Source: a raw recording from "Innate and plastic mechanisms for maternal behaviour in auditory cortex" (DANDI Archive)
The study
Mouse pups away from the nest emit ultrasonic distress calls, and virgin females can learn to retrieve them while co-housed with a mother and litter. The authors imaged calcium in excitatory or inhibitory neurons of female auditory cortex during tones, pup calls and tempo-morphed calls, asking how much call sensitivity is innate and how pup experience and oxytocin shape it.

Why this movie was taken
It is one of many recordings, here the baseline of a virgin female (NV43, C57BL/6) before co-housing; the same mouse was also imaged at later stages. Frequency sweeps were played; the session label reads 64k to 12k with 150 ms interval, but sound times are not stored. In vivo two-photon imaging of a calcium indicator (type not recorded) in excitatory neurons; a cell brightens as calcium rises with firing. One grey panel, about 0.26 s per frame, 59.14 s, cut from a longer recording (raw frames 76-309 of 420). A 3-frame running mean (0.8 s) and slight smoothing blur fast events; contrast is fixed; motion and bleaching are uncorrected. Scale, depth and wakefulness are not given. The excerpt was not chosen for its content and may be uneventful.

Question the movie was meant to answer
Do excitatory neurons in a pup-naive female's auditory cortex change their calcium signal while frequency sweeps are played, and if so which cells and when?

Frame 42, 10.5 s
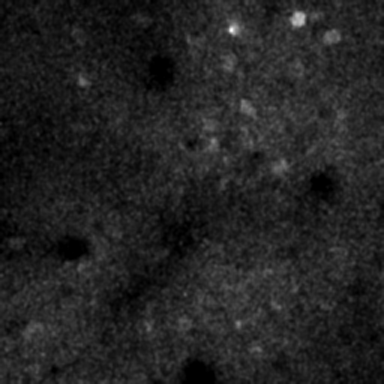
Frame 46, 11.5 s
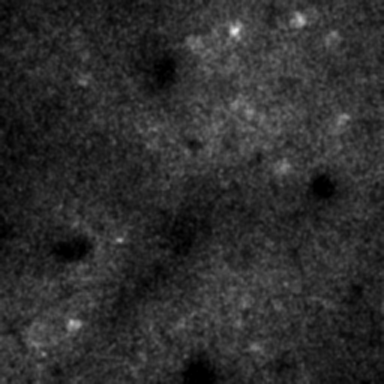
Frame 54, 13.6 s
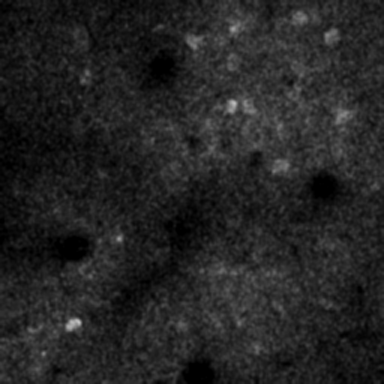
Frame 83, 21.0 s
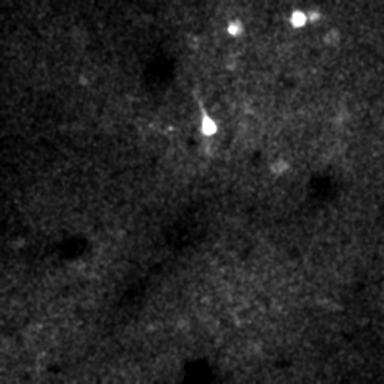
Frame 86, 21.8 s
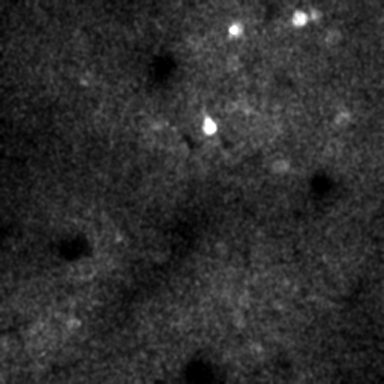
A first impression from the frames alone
A sparse local volley follows each field-wide bout by about 2.5-5 s, with changing members. Groups of neurons brighten at 3.8-5.1, 26.1-26.6, 35-36.5, 44.0-44.5 and 55.3-56.1 s, after the haze has largely cleared, with a smaller event near 14 s in the upper-edge cell. The delay is too long for an ordinary onset response. An offset response to a sound train, recurrent reactivation or rebound after inhibition could each produce it. Offset responses are known in auditory cortex, but the train's duration here is unknown. Membership varies: about ten cells near 5 s, four near 26.6 s, and a partly different set near 56 s. That suggests a local ensemble recruited with some probability and not a fixed chain, which is inference.

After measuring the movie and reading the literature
Neuron bursts between sounds, only loosely timed
In one mouse hearing sound sweeps, small groups of brain cells lit up together a few seconds after some of six field-wide responses, but not after every one and at variable delays, so this recording cannot show that the sound caused them.

What is missing comes first: there are no sound times, silent baseline or behaviour, and only six cycles. Whether sound sets the timing of the late firing is therefore untested.

Two kinds of activity are seen. Every 40 frames (10.24 s) the whole field brightens for about 1.3 s. Such regularity implies a triggered sound (inference). The response shrinks from 133 to 80 units over a stable base. Between bouts, cell bodies around the small gaps and at the upper edge flash. The flashes are local, survive registration and background subtraction, and come without detected focus change.

The reader's five groups are real at the stated times, but 'each bout' is wrong. Compact groups of three or more regions follow 4 of 6 bouts, and groups of six or more follow 3 of 6. When only soma-like regions are counted, just 1 of 6 exceeds chance coactivity. After the second bout one cell fires early, and cells 0, 19, 21 and 26 fire at 18.6-20.6 s instead, just before the third bout. The list left this event out, although two of its cells are the most regular members of the late groups.

Onsets do crowd 2.3-5.4 s after bouts: 34 of 47, against 19.5 expected. That window came from these data. When it floats, p is 0.08, 0.09 and 0.24 in three event sets and 0.03 in a hand-picked soma set; the cycle-to-cycle correlation is nil (p=0.47). The floating test has only 35-70% power, so the result is open in both directions. The truncated last cycle favours early events; the 0.8 s running mean is too short to create the delay.

The likeliest account is ongoing population events interleaved with sound responses, as known in mouse auditory cortex (PMC9534770). A rise in their probability after the sound is the main rival: the 14 group cells rose clearly above the haze in only 2 of 70 cell-bout pairs. Inhibition itself was not measured. A tied offset response (PMC5043382) or second sound fits poorly, since onsets spread over nearly 3 s. Changing membership on repeats is ordinary (PMC12685297). What would be new is only the delay preference, in one mouse.

No other opened movie shows it (0 of 5), but none has the same sounds or isolated 10 s cycles. The source paper was not readable.

From the spacing I infer about ten bouts in the 420 raw frames. Testing the pre-set 2.3-5.4 s window on the four or so unseen cycles, and on other sweep sessions with sound logs, would decide it.

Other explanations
1) Probabilistic post-stimulus rebound or release from inhibition, about 30%. FOR: the early excess; the 14 group cells rise clearly above local haze in only 2 of 70 cell-bout pairs. AGAINST: no tight delay, 2 of 6 cycles without a compact group; inhibition was not measured, and ring subtraction over-subtracts haze, so dips in bouts do not prove suppression.
2) Sound-train offset response, about 7%. FOR: OFF responses after 7 s tones are known (PMC5043382); train length unknown. AGAINST: onsets spread over nearly 3 s where an offset should recur at one phase.
3) Second sound or cue at a fixed phase, about 3%: same jitter argues against it; no sound log.
4) Movement or arousal after sound, about 4%: not recorded; lateral motion under 1 px.
5) Image artefact, about 1%: transients are local and soma-shaped, survive registration and local background subtraction, and show no detected focus change.

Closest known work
Nearest: PMC9534770 (opened passages): two-photon layer 2/3 auditory cortex; synchronous population events occur spontaneously (0.42 Hz awake, 0.51 Hz anaesthetised) and during sounds. Same: brief multi-cell events interleaved with sound responses. Left as new: only a possible 2.3-5.4 s preference after the sound response, not established here and not in the passages read.
PMC5043382 (opened passages): OFF responses after 7 s but not 1 s tones, with two-photon confirmation. Same: activity seconds after sound onset. Differs: locked to sound end, localised field.
PMC8186908 (opened passages): all-or-none stochastic sound responses in anaesthetised mouse. Same: trial failures. Differs: the direct population response, not a later local group.
PMC12685297 (opened passages): different ensembles on repeats of a tone. Same: changing membership. Differs: evoked directly by the tone.
Abstract only: PMC8057817 (network account of OFF responses); PMC12953763 (omission responses locked to expected sound).

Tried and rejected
Duplicate frames, lateral drift, saturation, bleaching and focus change as causes. Tight phase locking: 1.3 s scan (p=0.27-0.86) and cycle-to-cycle correlation (p=0.47). Cell-class split giving p=0.005: not relied on, because cells were selected partly by non-bout activity. Hand-picked soma set giving p=0.03: reported but not relied on, as it was chosen after seeing the data and is one of four sets. Ring-subtracted dips read as suppression: rejected, over-subtraction. Folding other movies at 10.24 s: uninformative where the schedule is irregular or unknown. Processing: the 3-frame running mean blurs onsets by roughly 0.3-0.5 s (inference), which cannot create a 2.4-5.2 s delay; the excerpt supplies only six cycles, the last truncated, and can bias the phase count towards early events.

